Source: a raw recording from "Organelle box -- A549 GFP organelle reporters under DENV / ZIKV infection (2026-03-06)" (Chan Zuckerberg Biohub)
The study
Live A549 human lung adenocarcinoma cells, each well carrying one GFP-tagged organelle marker, were imaged in 3D every 6 h on a spinning-disk confocal: two uninfected wells, one with Dengue virus and one with Zika virus per marker. Filming began a few hours after virus was added to the infected wells; no dose is given.

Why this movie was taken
It is one of 18 uninfected control fields for this marker (wells A5 and B5; this one is A5), for comparison with 9 Dengue and 9 Zika fields. It was not chosen for what it shows and may be uneventful. Left: GFP-tagged ATP1B3, a plasma membrane marker, as a maximum projection that may not span the cells' whole depth (gamma 0.7, fixed contrast; brightest parts can saturate). Right: label-free phase, one plane, same field. 0.353 µm per pixel. Only 4 frames, at 0, 6, 12 and 18 h after the first, so cells can move, divide or detach unseen between frames. No correction for bleaching, drift or focus. Fields of one well may overlap and are not independent replicates.

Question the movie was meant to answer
Without virus, what do the ATP1B3 signal, cell shape and cell layer look like over 18 h, and what, if anything, changes?

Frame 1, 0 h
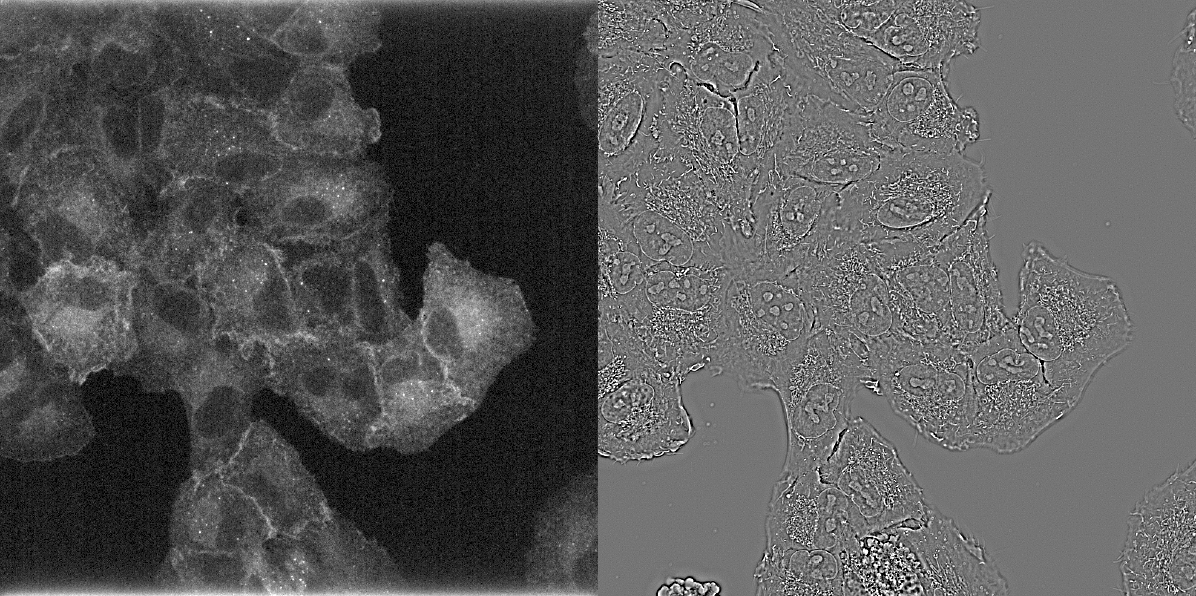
These A549 cells form a spreading epithelial island, and GFP-ATP1B3 shows where they keep one subunit of their sodium pump. ATP1B3 is the β3 subunit of the Na,K-ATPase. From other work, β subunits pair with the catalytic α subunit in the ER and allow it to reach the surface, where the pump exports three Na⁺ for two K⁺ imported, sustaining the gradients behind membrane potential, transport and volume control. With no virus here, the experiment asks how marker and layer change through growth, movement and imaging alone.

At the start the layer is subconfluent and mostly healthy. Flat, interphase cells have intact nuclei with several nucleoli and granular cytoplasm, and cells bordering bare substrate spread broad, thin margins into it. ATP1B3 lines many cell-cell contacts, where two membranes meet and stand edge-on, and forms a dimmer haze over cell bodies, from flat surface membrane plus probably some ER. Scattered puncta are probably endosomes or secretory carriers. Nuclei exclude the signal, and its level differs between neighbours, suggesting uneven expression or cell thickness. One cell holds two nuclear shadows, so may be binucleate. A coarsely granular, rounded body in the lower group may be a dying cell, so some loss may occur without infection.

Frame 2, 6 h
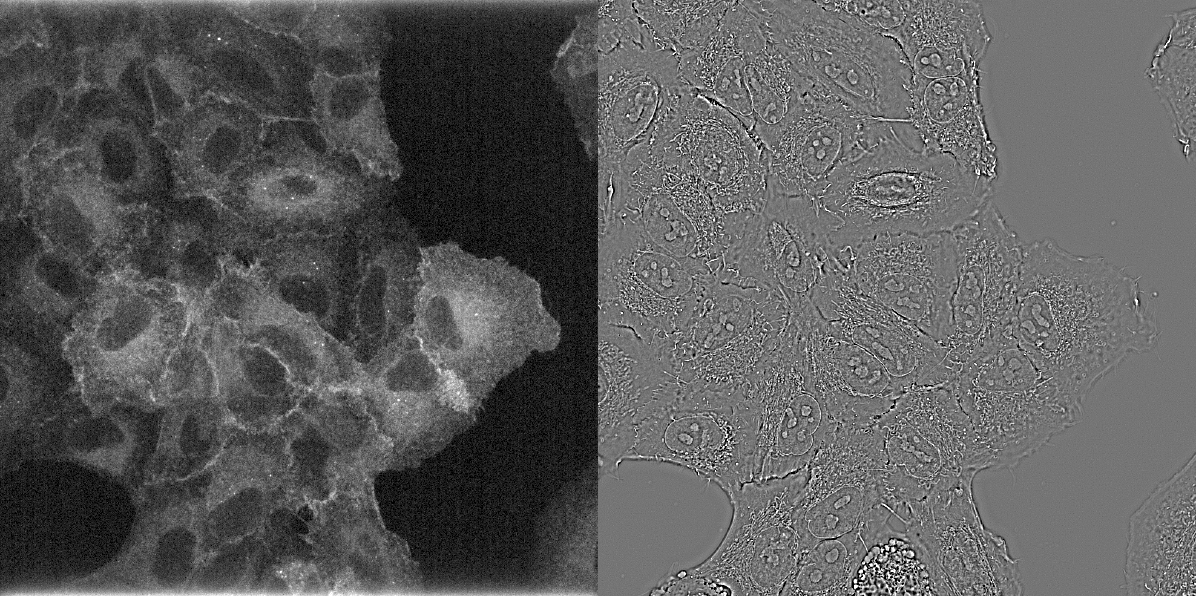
The uninfected layer is closing its gaps: cells have spread and moved into the open cleft between the main island and the lower group, leaving a continuous sheet where a narrow cellular bridge stood, and cover rises from about 61 to 71% of the view. The bay on the other side of that bridge has lost about half its visible area, and its smooth, concave edge suggests margin cells under tension, probably through actomyosin. Crawling and spreading could explain this without division; extra nuclei now lie here, but daughters cannot be told from arrivals after 6 h unseen.

ATP1B3 now lines curved contacts within the filled region, so neighbours have remade their shared borders, probably by moving existing surface protein along with the membrane, with some new delivery. Levels still differ between cells, with no layer-wide loss. Bright puncta are sparser across the layer, by a quarter to a half per area, while average cell signal has not fallen, so bleaching is an unlikely cause; fewer loaded vesicles or a change in focus could explain it. The free-edge cell has pushed its thin lamella from about 32 to 44 µm ahead of its nucleus. The coarsely granular body persists, so if it is dying, it has not yet detached.

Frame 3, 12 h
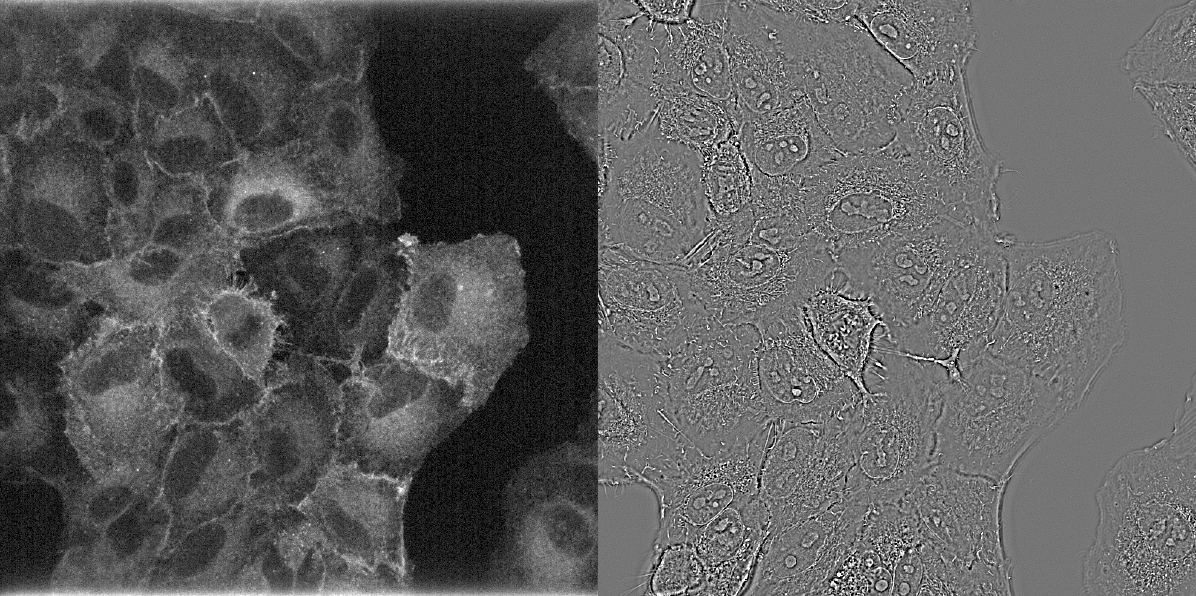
The uninfected layer keeps closing, but one cell inside it has pulled back from its neighbours. This compact, angular cell is fringed with retraction fibres, and a thin process joins a branched tether near small openings between cells. It is probably the spiky-edged cell already there at 6 h, now drawn in by actomyosin. Its bright ATP1B3 rim needs no extra pump: folded, steeper membrane adds up in projection. Mitotic entry is a leading explanation: in other cells, adhesions disassemble at that stage, margins retract and retraction fibres remain (PMC9106588). Its interior is thick and mottled without a clear nuclear outline, and the irregular ATP1B3-free shadow could be a nucleus or condensed chromosomes. No blebs show, so apoptosis is less likely; a contractile pulse or early extrusion remains possible. Another spiky, compact cell is cut by the view's border.

Elsewhere the bay has shrunk further and outlying cells have spread toward the island, while the free-edge cell has withdrawn about 11 µm of lamella, so margins also retract. Dim cells beside the compact one stay dim, favouring lasting expression differences. The granular material in the lower group now lies flat beside two intact nuclei separated by an ATP1B3-lined contact, so if it is the same cell, it has probably survived.

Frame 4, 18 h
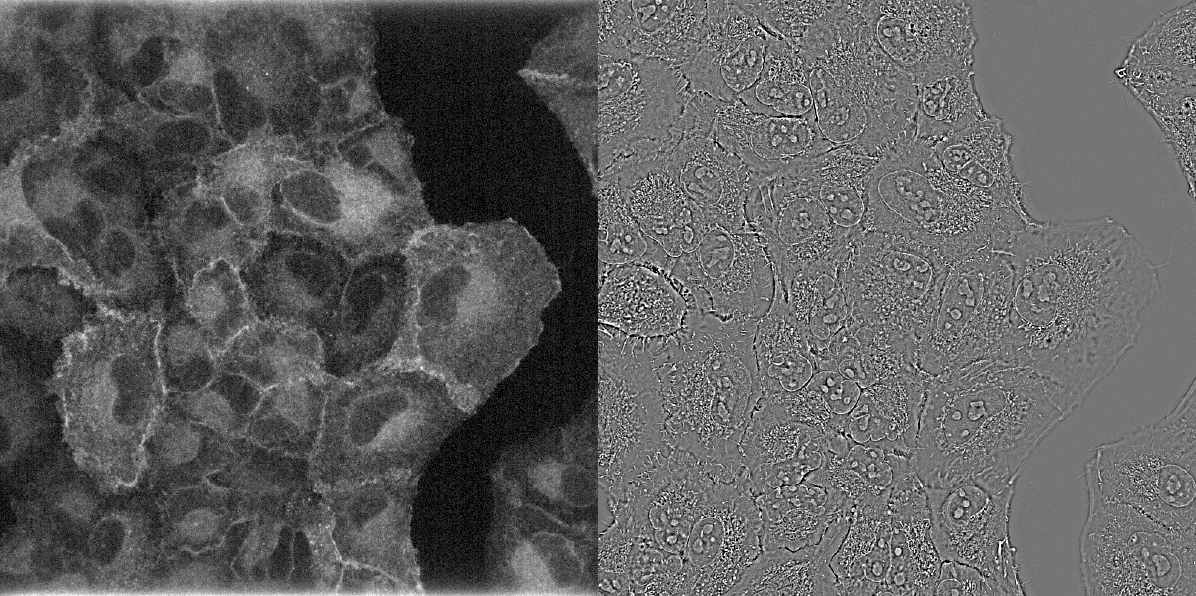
The layer has become more crowded as well as more continuous, with division the likeliest source of the crowding. About eight closely set nuclei fill the central region where about four lay before; most are smaller than their predecessors, several are scalloped, and ATP1B3 outlines many of the cells. Near the island's free margin, two especially small nuclei touch with a short ATP1B3 line between them, probably new daughters. Migration could still add some cells. More than one cell also occupies the lower outlying patch, where one large nucleus dominated before.

The inner openings have healed, and neither tether nor retraction fibres remain. A small, flatter cell with a continuous ATP1B3 rim sits near the retracted cell's old position: it may be that cell respread, or one of its daughters. Either would argue against extrusion. The inner bay is almost covered, with a sliver of bare substrate left at the view's border, and the free-edge cell has pushed its thin lamella outward again, so its earlier withdrawal was temporary. Another cell at the far side has become compact and spiky-edged, with no clear nuclear outline, so it may be entering mitosis; its ATP1B3 stays dim, so retraction alone does not guarantee a bright signal. The paired dim cells remain dim, at about three-quarters of the layer's median, and the marker shows no layer-wide loss or relocation: turnover of shape and contacts is normal here without virus.

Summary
This A549 layer stays in contact by continually trading shape and borders, while ATP1B3, the β3 subunit of the sodium pump, marks cell surfaces and contacts. From other work, β subunits act as chaperones that bring the catalytic α subunit to the plasma membrane (PMC8192048), where the pump maintains the Na⁺ and K⁺ gradients.

At 0 h the cells form a subconfluent island with open clefts and a narrow cellular bridge. By 6 h cells have moved and spread into the cleft, and ATP1B3 lines remade contacts. By 12 h the remaining bay has shrunk, while one cell inside the layer has pulled back, leaving retraction fibres and small openings. By 18 h the bay is almost covered and the openings closed, and the central region holds about eight mostly small nuclei where about four lay at 12 h. Division is the likeliest source, and the retracted cell may have been entering mitosis, but no division was seen directly. The free-edge cell's lamella spreads, withdraws and spreads again, probably through actin-driven protrusion and actomyosin pull.

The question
The movie answers this partly. Without virus, ATP1B3 remains on cell-cell contacts, with a dimmer haze over cell bodies and dark nuclei, in all four frames. Average cell signal does not fall over 18 h. Bright puncta become sparser per area between 0 and 6 h, then hold roughly steady; bleaching is an unlikely cause, but focus could contribute. No layer-wide loss or redistribution to another compartment appears, and brightness varies widely between cells throughout. The layer becomes denser and more continuous, covering about 61, 71, 74 and 80% of the view at 0, 6, 12 and 18 h. Single cells can contract, as at 12 h, so retraction alone is not evidence of infection. One field, 6 h gaps and uncorrected intensity leave division rate, death and small ATP1B3 changes unresolved. Comparison with virus needs the other fields.

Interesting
1. A cell inside the layer contracts by 12 h, and by 18 h small, flat cells occupy its place. This could be mitotic rounding followed by division, a contractile pulse, or failed extrusion. Contraction is clear; mitosis is favoured by the retraction fibres, the missing nuclear outline and the later small nuclei, but not proven. Imaging every 5 minutes with chromatin and myosin markers would separate these.

2. One upper-central cell has strong ATP1B3 around its nucleus at 6 and 12 h, and probably the same cell does at 18 h, when a bright line also borders its nucleus. It may hold β3 in the ER or Golgi, perhaps awaiting α subunit, or may simply be thick there. I am moderately sure of the pattern, unsure of its cause. ER and Golgi co-labels, surface staining and z-sections would test it.

3. Two adjacent dim cells stay dim at 12 and 18 h beside brighter neighbours, at about three-quarters of the layer's median signal. They could be sisters inheriting low expression, or unrelated cells with less tagged protein. Persistence is likely, lineage a guess. Tracking through division, with antibody against total β3 and α1, would show whether the pump or only the tag differs.

